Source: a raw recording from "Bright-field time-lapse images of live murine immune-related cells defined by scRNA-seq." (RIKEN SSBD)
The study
The depositors filmed single live mouse cells in bright field, then isolated each with an automated cell picker and assigned its type by single-cell RNA sequencing. One set covers three cell lines (T cell, leukemia, hematopoietic progenitor); the other covers primary peripheral blood mononuclear cells (CD4+ T, CD8+ T and B cells).

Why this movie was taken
It is one of many single-cell recordings, collected to pair images of live cells with sequencing-defined types; it was not chosen for a particular event. It shows one primary CD4+ T cell. Greyscale transmitted light, Nikon Ti2-E inverted microscope, 20x objective, one focal plane; brightness is optical contrast and depends on focus, not a reporter. 30 frames, 1 min apart, 0 to 29 min. The field is a 32 x 32 µm crop, enlarged 4x (bicubic) from 100 x 100 px, so fine detail is limited (0.08 µm per pixel as shown). Contrast is fixed; no frames were dropped or averaged. The crop appears re-centred on the cell (inferred), so travel across the dish cannot be read. No treatment or control is recorded; medium, temperature and substrate are unknown.

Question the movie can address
What do the cell's outline, size and internal texture look like over 29 min, and do they change?

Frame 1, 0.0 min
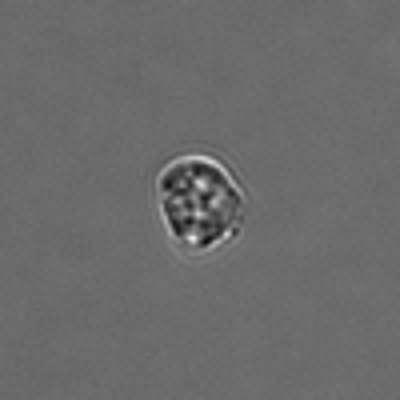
This is a single mouse CD4+ T cell from blood, a helper lymphocyte that in the body patrols between blood and lymphoid tissue, scanning other cells for peptide on MHC class II. Resting T cells are known to be mostly nucleus, with compact chromatin and a thin shell of cytoplasm holding a few mitochondria. Beneath the membrane, an actin-myosin cortex sets the shape: even tension keeps the cell round, while local actin growth or contraction makes it bulge, ruffle or polarise into a leading edge and a trailing uropod. The recording asks whether this unstimulated-as-far-as-recorded cell holds or changes its outline, size and texture over 29 min.

At the start the cell is about 7 by 8 µm, in the range of a small, non-blasting lymphocyte, and its continuous, sharply refracting margin suggests an intact membrane. It is not a perfect sphere: one side is smoothly domed, while the opposite flank is angular, with a small dense body at its edge that could be a short protrusion, a bleb or attached debris. The cortex is therefore probably under uneven tension, though one frame cannot show polarity or movement. The coarse mottling inside likely combines clumped chromatin and organelles, which unlabelled bright field at this focus cannot separate.

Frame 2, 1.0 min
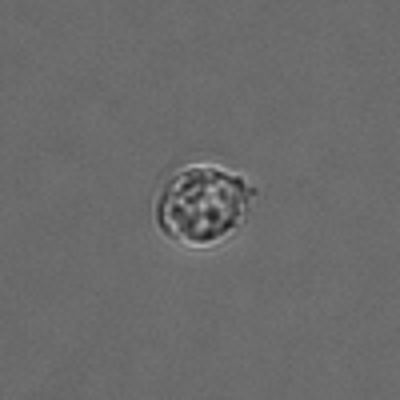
The T cell rounds up within a minute, while one spot on its edge draws out into a short, tapered projection about 1 µm long with a small dense knob at its tip. The domed, angular outline of about 7 by 8 µm becomes a nearly circular body about 7 µm across. Such speed fits actomyosin remodelling: cortical tension probably evened out over most of the surface, leaving one point where the membrane is pushed out by actin or held as a small tail. A blood lymphocyte can do this without any activating signal.

The knob may be the dense body seen earlier, now at a different place on the rim and joined to a peak of the cell edge, which makes loose debris less likely but does not exclude it. The internal mottling has also rearranged. The cell shifts by nearly 8 µm, about one body length, against the fixed background grain, whether by crawling, rolling or drift. Rolling could explain both the moved knob and the new texture, so the smaller outline need not mean lost volume; a focus change could add to the altered texture and rim.

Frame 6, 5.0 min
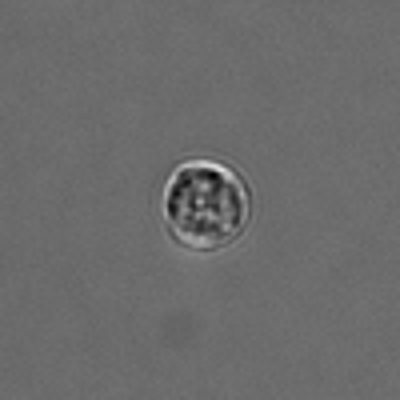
The T cell keeps reshaping its surface and ends the interval nearly round, about 7 µm across. The knobbed projection is no longer visible by 2 min, either retracted or turned out of view, while the cell bulges broadly at another site. At 3 min a granular, paler lobe about 2 µm wide sits beside a denser rounded body, with a notch where they meet at the margin. The dense body is probably the nucleus and the lobe organelle-bearing cytoplasm, squeezed out by cortical contraction or extended by actin.

This asymmetry does not settle into a front and rear. At 4 min a pale pocket and small bulge lie on the opposite flank, and by 5 min a smooth pale rim surrounds most of the dense interior, widest on yet another side. Either the cortex relaxes and bulges at new sites, or the cell rolls and shows an off-centre nucleus from different angles; one-minute sampling cannot decide. A faint background spot and the background grain shift together past the cell, showing its displacement slow from about 10 to 2 µm per minute, by crawling, rolling or drift. The similar final diameter gives no sign of sustained swelling or shrinkage.

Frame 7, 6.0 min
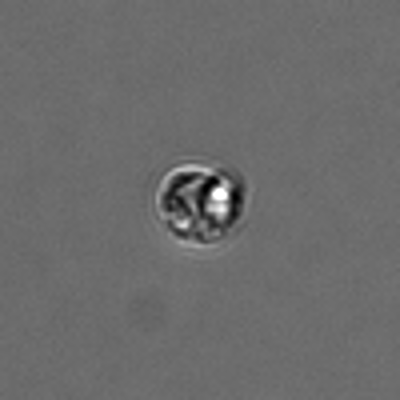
The T cell keeps its overall size, at about 7 µm across, but its mass is redistributed within a minute. The smooth pale rim that surrounded most of the interior at 5 min is now confined mainly to one side. On the opposite flank, a region about 3 µm wide strongly focuses light between two dark bands, with a slight break in the margin where it meets the rest of the cell. This looks like a rounded lobe overlapping the cell body, probably cytoplasm pushed up or down along the viewing axis by cortical contraction, or a bulging part of the nucleus acting as a lens. A newly swollen vacuole is possible but less favoured, because the whole texture changed along with it.

The coarser, higher-contrast interior also fits the cell rolling or shifting in focus, so it is not evidence of chromatin condensation. The continuous outline and unchanged diameter give no sign of lysis or bulk volume change.

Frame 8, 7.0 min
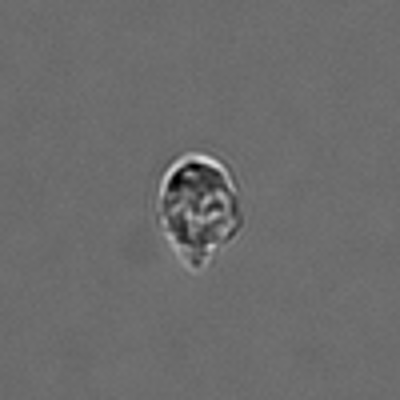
The T cell now takes on a polarised, pear-like shape: within a minute the round body of about 7 µm lengthens to roughly 9 µm while its width stays near 6.5 to 7 µm. One end is a smooth dome, and the opposite end tapers into a cone about 2 µm long, with a small dark inclusion near its tip. In migrating T cells, an actin-rich lamellipodium forms the front and a uropod the rear (PMC2808253). The cone looks like a uropod, but the cell has shifted about 5 µm past the background toward the cone's side, with the dome behind. If the cell is crawling, the cone is therefore more likely a leading protrusion; if it is drifting or rolling, position cannot name the front. An angular corner on one flank also suggests uneven cortical tension.

The strongly light-focusing region is gone, which weakens the vacuole reading and fits a lobe that was overlapping the body and has now swung into view or been reshaped. The longer outline could therefore be partly a turned view, and it does not show growth in volume.

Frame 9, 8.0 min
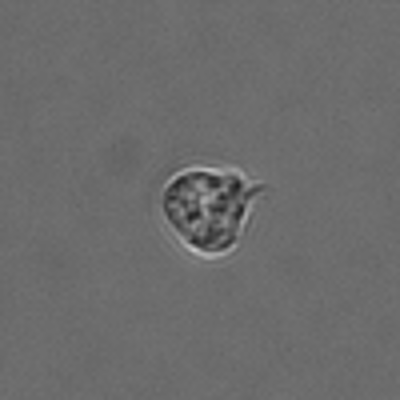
The T cell draws its mass back into a compact body, about 7 by 7.5 µm, and loses the broad cone within a minute. A thin, curved process about 2 µm long now leaves a different side, beside a small dense lobe and a slightly concave flank. Cortical contraction probably pulled the cone's cytoplasm back into the body. The cell has shifted about 7 µm past the background, still toward the side where the cone was, and the process stands at roughly a right angle to that path. It is therefore not plainly trailing, as a uropod tail or a stretched tether would be, unless the cell has turned; a new actin-supported protrusion fits as well, and an attached strand of debris is not excluded. The earlier pear shape was therefore either a transient polarity or one whose axis has swung round.

The dense cap under the dome has given way to finer, more even mottling across the cell. Redistributed organelles, a turned nucleus or a focus shift could each cause this, so it is not evidence of chromatin decondensation. The margin is well defined and the body size familiar, with no sign of lysis or swelling.

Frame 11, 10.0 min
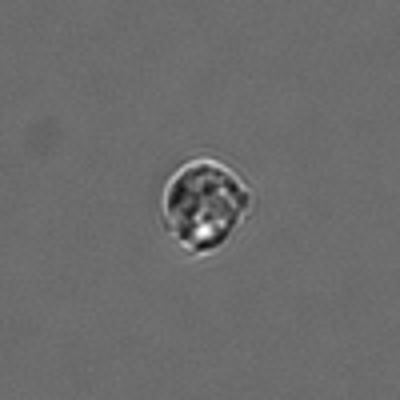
The T cell withdraws its thin process, or turns it out of view, without keeping a stable polarity. At 9 min the body is a compact oval about 6.5 by 7.5 µm, with no process and concentric, ring-like texture. By 10 min it is about 7 by 8 µm, with a dense knob about 1 µm wide near the side where the process emerged. The knob could be a contracted stub, the process viewed more end-on, or a new protrusion.

At another end, a spot about 1.5 µm wide again strongly focuses light beside a dark band, with a weak stretch of margin nearby. This resembles 6 min, so a lobe may form repeatedly or the cell may be rolling. The return weakens the argument I made at 7 min against a vacuole, since a lasting structure could turn in and out of view. Against the background the cell shifts about 4 µm each minute. By 9 min its path swings roughly a right angle toward the side where the process stood, then turns partly back, so the process may have marked a brief new front; a single turn could also be rolling or drift.

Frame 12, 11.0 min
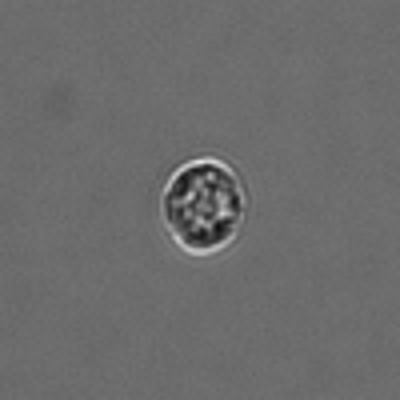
The T cell smooths its surface into a plain oval, about 6.5 by 8 µm, losing the dense knob within a minute. A dark patch now lies just inside the margin near the knob's former site, so cortical contraction probably drew the stub back into the body, although the cell turning could also hide it. Tension now seems more evenly spread, with only a faint, slightly uneven stretch of rim on that flank and no lasting front or uropod.

The strongly light-focusing spot has disappeared too, and the weak margin beside it is now continuous. A lobe that was reabsorbed, a lasting structure that turned away or a focus shift each fits, so the vacuole question stays open. The finer, evenly spread mottling is not evidence of a chromatin change. Similar size and a sealed-looking outline again give no sign of lysis or swelling. The faint background spot moves another 3 µm or so relative to the cell, so displacement probably continues, by crawling, rolling or drift.

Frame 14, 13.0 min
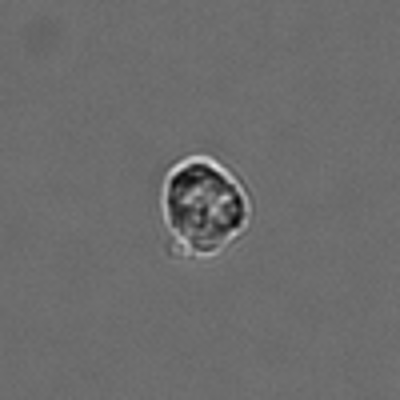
The T cell pushes out new lobes from a smooth oval, then takes most of the bulge back, so its cortex stays active. At 12 min a rounded lobe projects about 2 µm from one flank, with a notch between it and a second bulge at the end opposite the dome. Local actin growth, or cytoplasm squeezed out by myosin contraction, would fit. By 13 min the lobe has broadened into a blunt shoulder, and a knob about 1.5 µm wide sits beside the second bulge; it could be a bleb, a retracting stub or attached debris.

The background spot recedes another 2.5 to 3 µm each minute. If it is fixed, the cell is moving toward its bulging side with the dome behind, which would suit crawling with protrusions in front, though rolling or drift remains possible.

The body stays near 7 by 8 µm with a largely continuous margin, giving no sign of lysis or sustained swelling.

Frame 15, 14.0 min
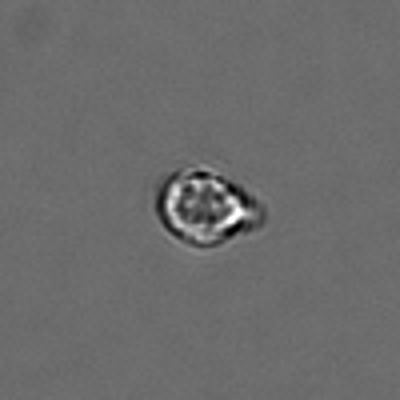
The T cell gathers into a teardrop, pulling in its lower bulge and knob and drawing out the flank that carried the blunt shoulder. The body is now about 8.5 to 9 µm long and 6 to 6.5 µm wide, with a smooth dome opposite a taper ending in a faint cap about 1.5 µm across. The cap may be thin cytoplasm pushed out by actin, a bleb or a small uropod, possibly above or below the main body; a rolled view remains possible.

The background spot recedes only about 1 µm, so displacement seems slower, though re-centring on the new shape could account for some of this. If the spot is fixed, the taper lies roughly on the advancing side, which favours a protrusion over a trailing uropod.

The rim has reversed contrast, now dark outside and pale inside, which points to a focus change, perhaps because the cell rose or sank. The altered interior is therefore not evidence of nuclear condensation or death, and the longer outline does not show swelling.

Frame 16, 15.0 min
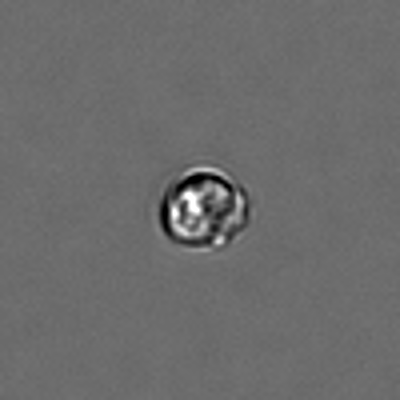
The T cell pulls its taper back within a minute and rounds up, shortening from about 9 µm to 7 µm while staying roughly 6.5 µm wide. In place of the narrow cap it carries a low, pale crescent about 1.5 µm deep and 4 µm along the margin, set off from the denser rounded body by notches. This resembles the dense body and lobe of 3 min, so the crescent is probably cytoplasm beside an off-centre nucleus. Cortical contraction may have gathered the taper into it, or actin may be broadening the protrusion; a bleb or a rolled view would look similar. Its breadth slightly favours a protrusion over a uropod.

A light-focusing spot under 1 µm across sits at one notch, and could be a membrane fold, a small bleb, a vesicle or debris. The interior is again coarse and uneven, which reorientation or focus could explain. The background spot has left the field, but the background grain shows the cell still displaced, by about 4 µm, along a path that runs past the crescent rather than toward it. The crescent is thus no clear front. The outline gives no sign of lysis or lasting swelling.

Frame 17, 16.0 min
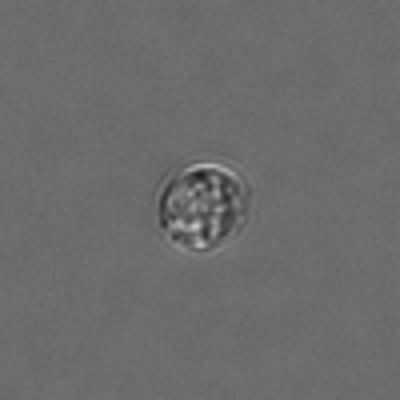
The T cell evens out its outline within a minute and becomes almost circular, about 7 µm across. It takes in most of the crescent and erases the notches that set it off from the denser body. A faint, thin sliver of margin remains on that side, so the lobe probably flattened as cortical tension evened out and its cytoplasm spread around the nucleus. It could also have turned partly above or below the body. Once more, a bulge has not matured into a lasting front or uropod.

The small light-focusing spot may now be the one just inside the nearby margin, about 1 µm away, which would favour a membrane fold or vesicle over loose debris, but its identity is uncertain.

Rim and interior contrast drop sharply, and the mottling becomes finer. A focus change or a flatter cell fits best. Loss of dense contents through a leaky membrane could also lower contrast, but there is no clear swelling or rupture, so one frame does not show death or chromatin decondensation.

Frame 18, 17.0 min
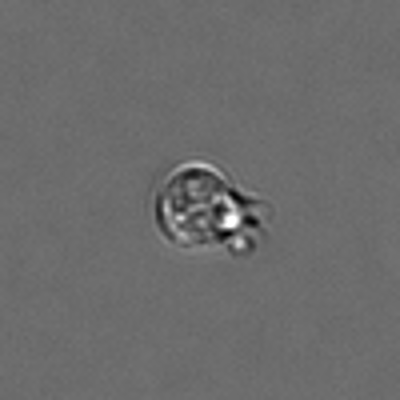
The T cell abruptly polarises, throwing out a cluster of processes from one flank within a minute while the rest of its body stays a smooth dome. The nearly circular cell becomes a body about 6.5 to 7 µm across with a faint, thin-edged extension reaching about 3 µm beyond it, crossed by dark ridges, and a rounded knob nearly 2 µm wide beside it. These arise where the sliver of margin lay at 16 min, so the flattened lobe has probably been pushed out again. Actin growth could make the thin sheet and ridges, and cortical contraction could inflate the knob as a bleb; attached debris is possible for the knob. The cell shifts about 6 µm past the background, and the cluster lies on the forward half of that path, so a trailing, ruffled uropod is less likely unless the movement is only drift.

A strongly light-focusing spot about 1.5 µm wide sits at the base of the processes, which suits thick or folded cytoplasm there, though a vacuole is not excluded. The sharper rim weakens the leakage reading of 16 min. Blebbing confined to one side and seen in one frame does not establish apoptosis.

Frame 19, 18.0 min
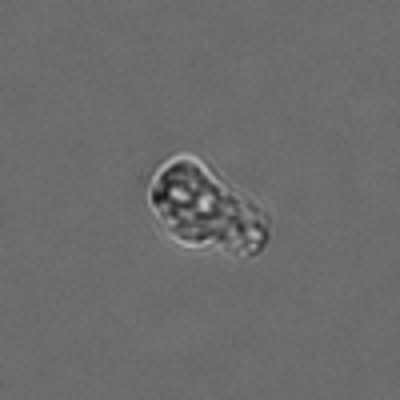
The T cell consolidates its cluster of processes into one broad, granular lobe on the same flank, so for once its polarity carries into the next minute and grows. It lengthens to about 11 µm, its longest so far. A smooth, dense body roughly 6 by 7 µm narrows on one flank into a lobe about 4 µm wide, with small refractile granules near its tip. The body probably holds the nucleus, while the thinner lobe holds cytoplasm with mitochondria and vesicles. In migrating T cells, organelles gather like this in a myosin-contracted uropod. Yet the cell shifts nearly 6 µm past the background with the lobe on its forward side and the smooth dome behind. If it is crawling, the lobe is more likely a protrusion than a uropod; if it is drifting, this cannot be told.

The separate knob is no longer distinct and may have merged into the tip, making loose debris less likely. The strongly light-focusing spot has given way to weaker spots inside the body, which favours folded cytoplasm over a lasting vacuole, though focus also changed. The outline looks continuous and no fragments have separated, so I see no sign of apoptotic break-up.

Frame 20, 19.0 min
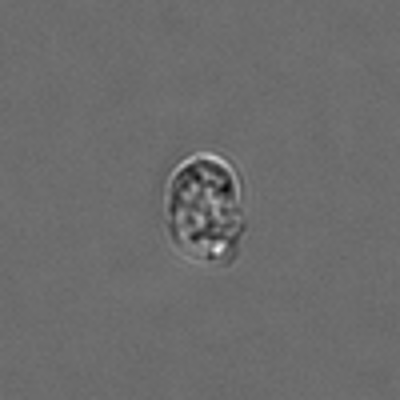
The T cell pulls its granular lobe back in within a minute but keeps its front-to-rear asymmetry, so this polarity outlasts the earlier brief ones. It shortens from about 11 to 9 µm and the narrow neck disappears, leaving an oval about 6 µm wide. One end is still a smooth, dense dome. The other is a paler cap about 1.5 to 2 µm deep, with a small ridge on its flank and a faint fold of margin at its corner. Cortical contraction probably drew the lobe's cytoplasm back against the dense, probably nuclear, body, leaving the cap as a remnant. The long axis has swung by roughly 30 to 40°, so turning or tilting may account for part of the shortening.

A strongly light-focusing spot about 1 µm wide now sits in the cap. It could be gathered granules, folded membrane or a vesicle, so its return weakens my 18 min preference for folded cytoplasm over a vacuole. The shortening of the lobe, with no fragments released, fits reversible remodelling better than break-up.

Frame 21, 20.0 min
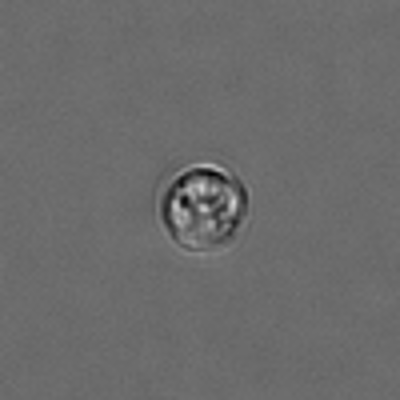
The T cell dismantles its polarity within a minute and rounds up, so the front-to-rear asymmetry that began at 17 min lasts only about three minutes. The oval of about 9 by 6 µm becomes an almost circular body about 7 µm across, without the pale cap, flank ridge or fold of margin. Cortical tension probably evened out and drew the cap's cytoplasm back around the nucleus. Simply turning end-on would show a body about 6 µm wide, so the wider outline favours real rounding, and a sphere of this size holds roughly the same volume as the earlier oval. Some tilting remains possible.

The strong light-focusing spot in the cap is gone. A weaker one near the cell centre could be the same structure or an unrelated one, leaving the vacuole question open. The darker band inside the margin and coarser interior fit a thicker, rounder cell or a focus shift, not necessarily chromatin condensation. With no blebs or fragments visible, the case for reversible remodelling over apoptotic break-up grows stronger.

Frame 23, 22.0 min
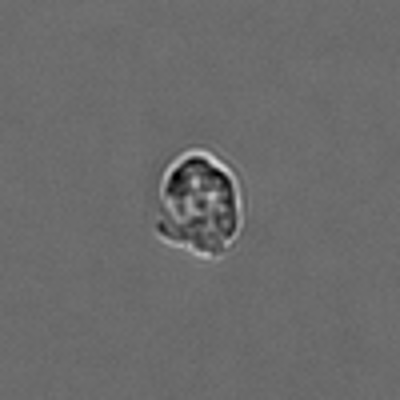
The T cell stays round for only about a minute before it polarises again. At 21 min the body is still about 7 µm across, but one side has a sharp notch, with a strongly light-focusing spot about 1 µm wide just inward of it. By 22 min the cell is about 8.5 µm long and 6.5 µm wide. From the notched side it extends a low granular lobe and a thin, curved process about 3 µm long, partly lying against the body, while the opposite end is a dense, slightly angular dome.

The notch probably marks uneven cortical tension or a fold where cytoplasm was gathering, out of the focal plane, before actin growth or contraction pushed it outward. The cell also shifts faster past the background, by about 8 and then 11 µm in a minute, toward the notched side. The lobe therefore leads, and the process, to one side of the lobe, does not trail behind as a uropod tail or tether should; a ruffle edge seen side-on fits better if the cell is crawling. Drift or a rolled view is also possible.

The spot vanishes as the lobe appears, which modestly favours overlapping or folded cytoplasm over a vacuole, although the rim also shows a focus change. The dense dome is therefore not evidence of chromatin condensation, and no fragments have separated.

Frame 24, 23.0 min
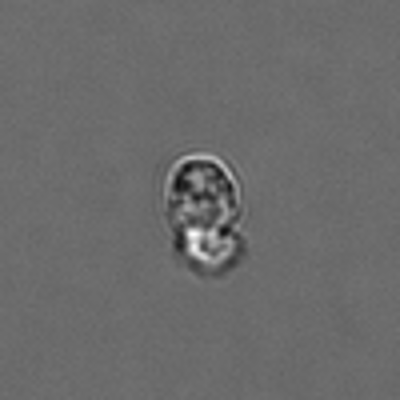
The T cell keeps the polarity it began at 22 min and gathers its low granular lobe and thin process into one compact lobe at the same end. The cell is now about 9 to 10 µm long. Its smooth, dense dome, about 6 µm wide, meets a lobe about 3 µm deep and 4 µm wide at a notched neck. The curved process is no longer distinct, so it was probably drawn into the lobe or folded over it, although it could have turned out of view. Cortical contraction at the neck could be squeezing cytoplasm into a bleb, while actin growth could instead be thickening a protrusion. The cell's shift past the background slows to about 3 µm, still toward the lobe, so a trailing uropod is less likely unless the cell is only drifting.

The lobe is pale inside with a dark surround, the reverse of the body. Both contrasts appear in the same frame, so a focus change of the whole field cannot explain it, and the lobe probably sits above or below the body. Because the strong light-focusing returns as part of the lobe, it favours out-of-plane cytoplasm over a lasting vacuole. The lobe remains attached, with no sign of fragmentation.

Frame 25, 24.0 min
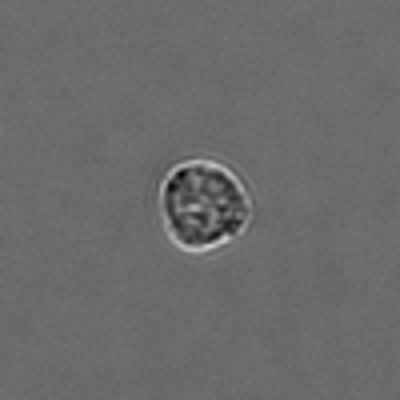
The T cell takes its compact lobe back into the body within a minute, so the polarity that began at 22 min lasts only about two minutes, much like the 17 to 19 min episode. The notched neck disappears, and a cell 9 to 10 µm long becomes a rounded body about 7 to 7.5 µm across. The dome was only about 6 µm wide, so an end-on view alone would not explain this breadth. Cortical tension probably drew the lobe's cytoplasm back around the nucleus, although slight flattening could add width.

Rounding is incomplete: one flank keeps a blunt corner with a small kink in the margin, perhaps the lobe's remnant after the cell turned, or a new bulge starting.

The strongly light-focusing region goes with the lobe, and nearly the whole rim now shares one contrast, which supports out-of-plane cytoplasm over a vacuole. A weaker central band could be a fold or organelles. No fragment is left behind, which again fits reversible remodelling better than apoptotic break-up.

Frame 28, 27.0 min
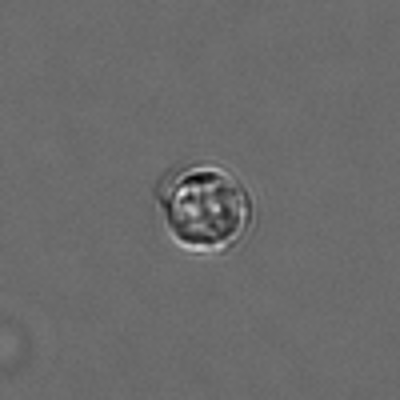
The T cell keeps testing its surface without holding a front and rear. At 25 min the blunt corner has become a granular flank with a weak, uneven margin. By 26 min the cell is an oval about 8 by 6.5 µm, with a pale pointed cap about 1 µm deep beyond the dense, probably nuclear, body. By 27 min it is nearly circular, just under 7 µm across. Cortical contraction probably drew the cap in, though it could have turned out of view.

A faint, thin process, 1 to 1.5 µm long, now leaves a flank about a quarter-turn from the cap's site, with a faint arc beside it that could be a thin membrane sheet. The cell shifts about 6 to 11 µm each minute past the background, toward the side where the cap formed. The cap therefore leads, while the process lies on the rear half, somewhat favouring a retraction tail or tether; rolling, drift or a new protrusion remains possible.

The dark arcs inside the rim and bright central spots fit rounding or a focus shift, and there is no sign of swelling or break-up.

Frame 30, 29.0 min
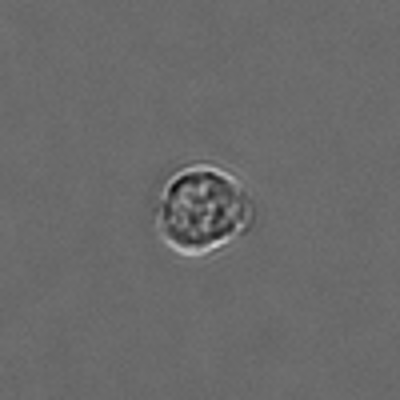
The T cell ends the recording still remodelling: it throws out a knob and folds it back into a low lobe within two minutes. By 28 min the thin process is gone, and a strongly refracting knob about 1 to 1.5 µm wide stands on the roughly opposite flank, beside a granular, poorly defined margin. By 29 min a pale cap about 1 µm deep has replaced it, on a body about 7.5 µm across. Cortical contraction or actin growth probably made the knob, and its cytoplasm then spread or was drawn in, though a turned view remains possible.

The knob stands well over a quarter-turn from the 26 min cap, and the final cap about a quarter-turn from it. The cell keeps shifting about 5 µm each minute past the background, and both the knob and the cap lie to the side of that path. They therefore look more like bulging at changing sites than one recurring front. Rolling or drift is not excluded.

Over 29 min the outline and texture change repeatedly and reversibly, while the compact size keeps returning near 7 to 8 µm, without visible lysis, sustained swelling or fragmentation. The texture alone reveals no chromatin change.

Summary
A CD4+ T cell is a dense nucleus in a thin shell of cytoplasm, shaped by an actomyosin cortex. Known mechanisms suggest that actin growth or cortical contraction pushes cytoplasm to one side, and evening tension draws it back; neither was imaged. This cell repeats such a cycle. It starts slightly angular (0 min), rounds up with a knobbed projection (1 min), forms a granular lobe (3 min), becomes pear-shaped (7 min) and bears a thin process (8 min). It lobes again at 12 min, tapers at 14 min and carries a low crescent at 15 min before rounding at 16 min. The strongest polarity runs from 17 to 19 min, reaching about 11 µm at 18 min, and is gone by 20 min. A second lobe, at 22 to 23 min, is taken back by 24 min. Smaller caps, a process and a knob follow, ending with a low cap at 29 min. Each shape lasts only minutes, though turning may account for some of the changes. Meanwhile the cell is displaced about 140 µm past the fixed background, nearly straight, at roughly 2 to 11 µm per minute. This need not be crawling: a round, unpolarised B cell and a nearly round CD4+ T cell in the same dataset shift similarly far in a similar direction, so drift or rolling probably contributes.

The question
The movie answers clearly for outline, partly for size and only weakly for texture. The outline changes repeatedly and reversibly: angular at 0 min, with a process at 8 min, lobed at 18 and 23 min, nearly circular at 16 and 20 min. Projected length varies from about 7 to 11 µm, but the compact body keeps returning to about 7 to 8 µm (0, 20 and 29 min), with no sign of sustained swelling or shrinkage. One focal plane cannot measure volume. Texture ranges from coarse (0, 15 min) to fine (8, 29 min), but nuclear turning, organelle movement and focus cannot be separated, so it reveals no chromatin state. Even a stationary, round CD4+ T cell in the dataset rearranges its mottling every minute. I saw no lysis or fragmentation.

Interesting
1. Protrusions favour one broad side. The projection and bulge at 1 and 4 min, the process at 8 min, the taper and crescent at 14 and 15 min, the lobe at 17 to 18 min, and the knob and cap at 28 and 29 min face broadly the same way; the larger lobes at 7, 18 and 23 min lie toward the cell's displacement. Exceptions include 3, 13 and 27 min. Lobes on the forward side suit leading protrusions better than uropods, if the cell crawls. Confidence is moderate to low. Tracking beside passive beads, with labelled F-actin and myosin, would separate crawling from drift and front from uropod.

2. Polarity collapses within about two to three minutes (17 to 19, 22 to 23 min). This could reflect excitable cortical signalling or failed adhesion. Elsewhere, T cells without intact microtubules lose stable fronts and uropods and bleb instead, through ROCK (PMC2808253); nothing here shows the same cause. I am fairly confident the lobes are transient, but not that they are rhythmic. Faster volumetric imaging, many cells, and ROCK or Arp2/3 inhibition would test this.

3. Strongly light-focusing spots come and go with several lobes (6, 17, 23 min), though not always (19 min). Out-of-plane cytoplasm is likelier than a vacuole, with moderate to low confidence. Focal stacks with membrane, mitochondrial and nuclear dyes would decide, and would show whether the dense body is the nucleus.

